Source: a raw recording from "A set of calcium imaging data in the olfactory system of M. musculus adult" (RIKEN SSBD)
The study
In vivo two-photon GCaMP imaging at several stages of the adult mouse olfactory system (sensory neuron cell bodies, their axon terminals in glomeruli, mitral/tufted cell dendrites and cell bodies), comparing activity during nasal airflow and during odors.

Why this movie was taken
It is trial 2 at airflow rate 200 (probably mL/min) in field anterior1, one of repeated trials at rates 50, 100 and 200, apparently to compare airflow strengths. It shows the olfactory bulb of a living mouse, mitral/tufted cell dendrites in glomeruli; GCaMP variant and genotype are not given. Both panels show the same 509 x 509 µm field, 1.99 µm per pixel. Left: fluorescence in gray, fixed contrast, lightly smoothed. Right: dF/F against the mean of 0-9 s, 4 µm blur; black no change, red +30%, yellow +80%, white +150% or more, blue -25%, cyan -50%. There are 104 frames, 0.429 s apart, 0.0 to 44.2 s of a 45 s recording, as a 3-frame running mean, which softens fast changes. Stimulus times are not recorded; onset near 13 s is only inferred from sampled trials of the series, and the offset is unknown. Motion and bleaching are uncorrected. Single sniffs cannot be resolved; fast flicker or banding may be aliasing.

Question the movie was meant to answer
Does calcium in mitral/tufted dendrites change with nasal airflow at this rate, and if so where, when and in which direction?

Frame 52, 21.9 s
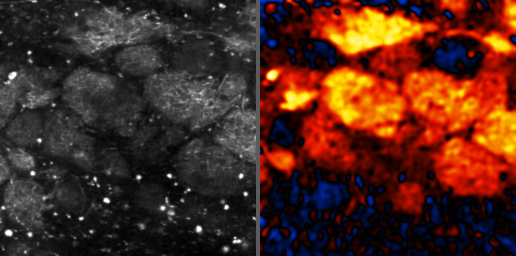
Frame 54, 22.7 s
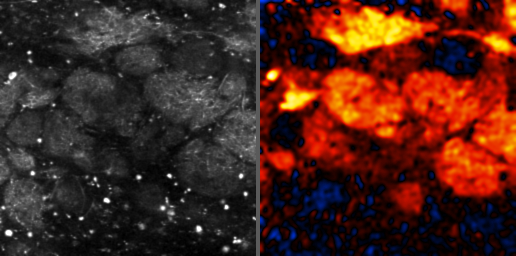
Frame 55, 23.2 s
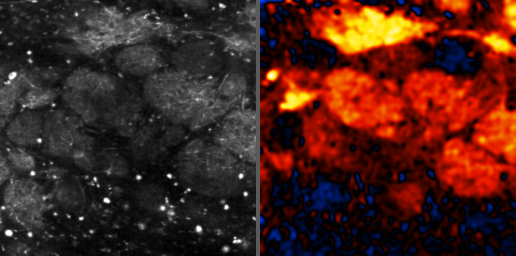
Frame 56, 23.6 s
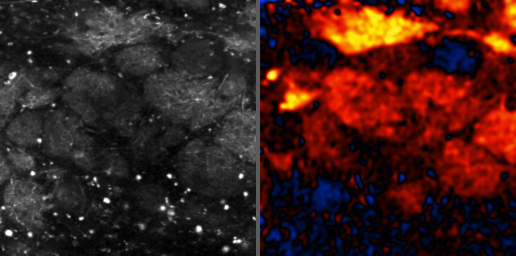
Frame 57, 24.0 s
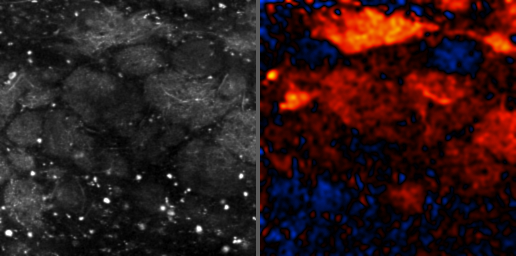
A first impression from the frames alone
A glomerulus that airflow hardly excites rises after the inferred offset and stays active for many seconds. The frames show this territory at or patchily below baseline while its neighbours are strongly excited. It fills to about 8% at 24.5 s and about 20% by 28 s, and is still raised at 31-32 s. The notes report the same late rise in repeats, and near 24-25 s at rate 50, when neighbouring excitation has ended several seconds earlier. That timing argues against simple release from those neighbours. Inference: it may receive input from sensory neurons that respond to the pressure or flow drop, from odor in returning room air, or from slow rebound. An airflow-offset glomerulus would mean the bulb signals the end of flow as well as its start.

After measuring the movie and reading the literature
A smell-map unit active late, near airflow's end
In a mouse's olfactory bulb, one round cluster of dendrites stays near rest through most of a nasal airflow test and then becomes active for about ten seconds in all six recordings opened, starting near the likely end of the airflow, although the airflow times were not recorded.

The claim that this glomerulus reports the end of airflow could not be tested directly. There are no valve times, no trials without airflow and apparently one flow duration. What is seen is narrower and solid.

Most glomeruli in this field brighten at about 13 s, when nasal airflow seems to begin. One round glomerulus at the left edge, about 75 µm across, returns to near baseline after an onset blip, stays there while neighbours are lit at rate 200, then brightens to a peak near 26-30 s and fades over several seconds. In the main movie it goes from +0.3% at 18-22.5 s to +28% at 27-32 s. The late rise occurs in 6 of 6 movies at rates 200, 100 and 50, with steps of 0.16-0.28 against at most 0.05 before the stimulus, and survives drawing the outline from the other five movies.

The surrounding ring barely changes during the late rise, but brightens more than the core during the onset blip, so the blip is probably mostly blurred neighbour light. Drift is at most 0.35 pixel; saturation, repeated frames and display scaling do not explain it. The three-frame mean cannot make a ten-second rise, but blurs its start.

Timing is mixed. At rates 200 and 100 driven glomeruli begin to fall at 22.2-23.5 s, and the late glomerulus starts at 22.7-23.0 s in 3 of those 4 movies. Over all six, 4 starts (22.7-23.7 s) fit the likely end of flow; 2 are earlier, 21.7 s in 200_3 and 21.1 s in 50_4. At rate 50 no marker fixes the end of flow. I put a response caused by flow ending at about 60%, and a delayed response to onset, or recovery during flow, at about 30%. A second candidate glomerulus failed at rates 100 and 50 and is withdrawn as support.

The mechanism is untested. At rate 50 nearby glomeruli are quiet seconds earlier, which argues against simple release from them; more distant ones are still active. Rebound, room odor, resumed breathing and pressure drop all remain.

OFF responses are known in mouse bulb: in PMC3578271 2% of responding glomerular regions responded at odor offset, with duration varied as proof. What is left as new is a possible case with airflow in mitral/tufted dendrites, one glomerulus, one field, presumably one animal. The likely source paper (Iwata et al. 2017, cited) was not readable. Varying flow duration with recorded nasal pressure would decide it.

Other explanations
1. Slow delayed response to flow onset, or gradual recovery during flow. For: same clock time at every rate, and a start before the likely offset in 2 of 6. Against: 3 of 4 starts at rates 200 and 100 coincide with the driven fall. About 30%; not excluded.

2. Release from strongly driven neighbours (one mechanism within the offset account). For: bulbar lateral inhibition is established. During flow at rate 200 A's core is -1, 12, 1 units while the ring is 26-38, slightly less than the onset core/ring ratio (0.19-0.37) would predict from blur, so mild hidden suppression is possible. Against: at rate 50, C, E, B and J are at -4 to +6% by 18-22.5 s, yet A rises seconds later. Distant glomeruli (H, and the one at y 84, x 233) are still active then, so only nearby neighbours are argued against.

3. Odor returning in room air, or resumed breathing. For: slow build to 26-30 s and waning. No test; no breathing trace.

4. Bleed from bursting B. Against: ring -2 to +4 units late, and B is at 0-3% at 27-32 s at rates 100 and 50. Rejected.

5. Drift, focus, bleaching, saturation, hemodynamics. Against: checks. Under 3%.

6. Spontaneous activity at chance times. Against: 6 of 6 in the same window. Small later bumps in A show that some ongoing activity exists.

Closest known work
Nearest: PMC3578271 (opened passages). Mouse juxtaglomerular cells have OFF responses to odor offset, proven by varying odor duration; 2% of 91 responding glomerular regions were OFF. Same: rare OFF glomeruli in mouse bulb. Differs: odor, mostly juxtaglomerular cells, and a duration test that is missing here. Left as new: a possible OFF case with nasal airflow in mitral/tufted dendrites, repeated 6 of 6.

PMC6397952 (opened passages): a subset of mitral/tufted units responds to odor decrements, OFF-like; airflow held constant.

PMC8691435 (opened passages): honey bee glomeruli excited or inhibited by clean airflow; no late OFF glomerulus in the passages read.

PMC8127944 (opened passages): odor plumes; Methods cite inhibition-induced rebound in tufted cells. Mechanism lead only.

PMC8059884 (opened passages): mitral/tufted suppression mostly matched by suppressed glutamate input; odor. Mechanism lead only.

PMC13116878 (opened passages): airflow shapes basal glomerular activity; no offset response in the passages read.

PMC8275716, PMC11908152: opened, nothing relevant found. PMC3027679: abstract only.

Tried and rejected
Second OFF territory K (x 221, y 218): narrowed. At rate 200 it steps +0.16, +0.31, +0.14 (3 of 3) from near baseline, but at rates 100 and 50 it is already up to 12-19% before 22.5 s, and its step is only 0.09, 0.11 and 0.02, the last below its own pre-stimulus null of 0.060. It was also chosen from the mean of the same movies. Not counted as support.

Bleed from B or other neighbours: rejected for the late rise; probably explains most of the onset transient. Motion, saturation, repeated frames, display colours: rejected. Averaging: the 3-frame mean cannot create a ten-second local rise, but blurs its start; the outline is not the cause (leave-one-out). Clear dip below baseline during flow: not seen. Larger response at rate 200: three movies against one and two, not claimed. The 'arc' mask in a check merged with background (61,788 px) and was not used. The bright spot at (y 31, x 58) has variable late bumps and a strong flow response, so it was not counted.

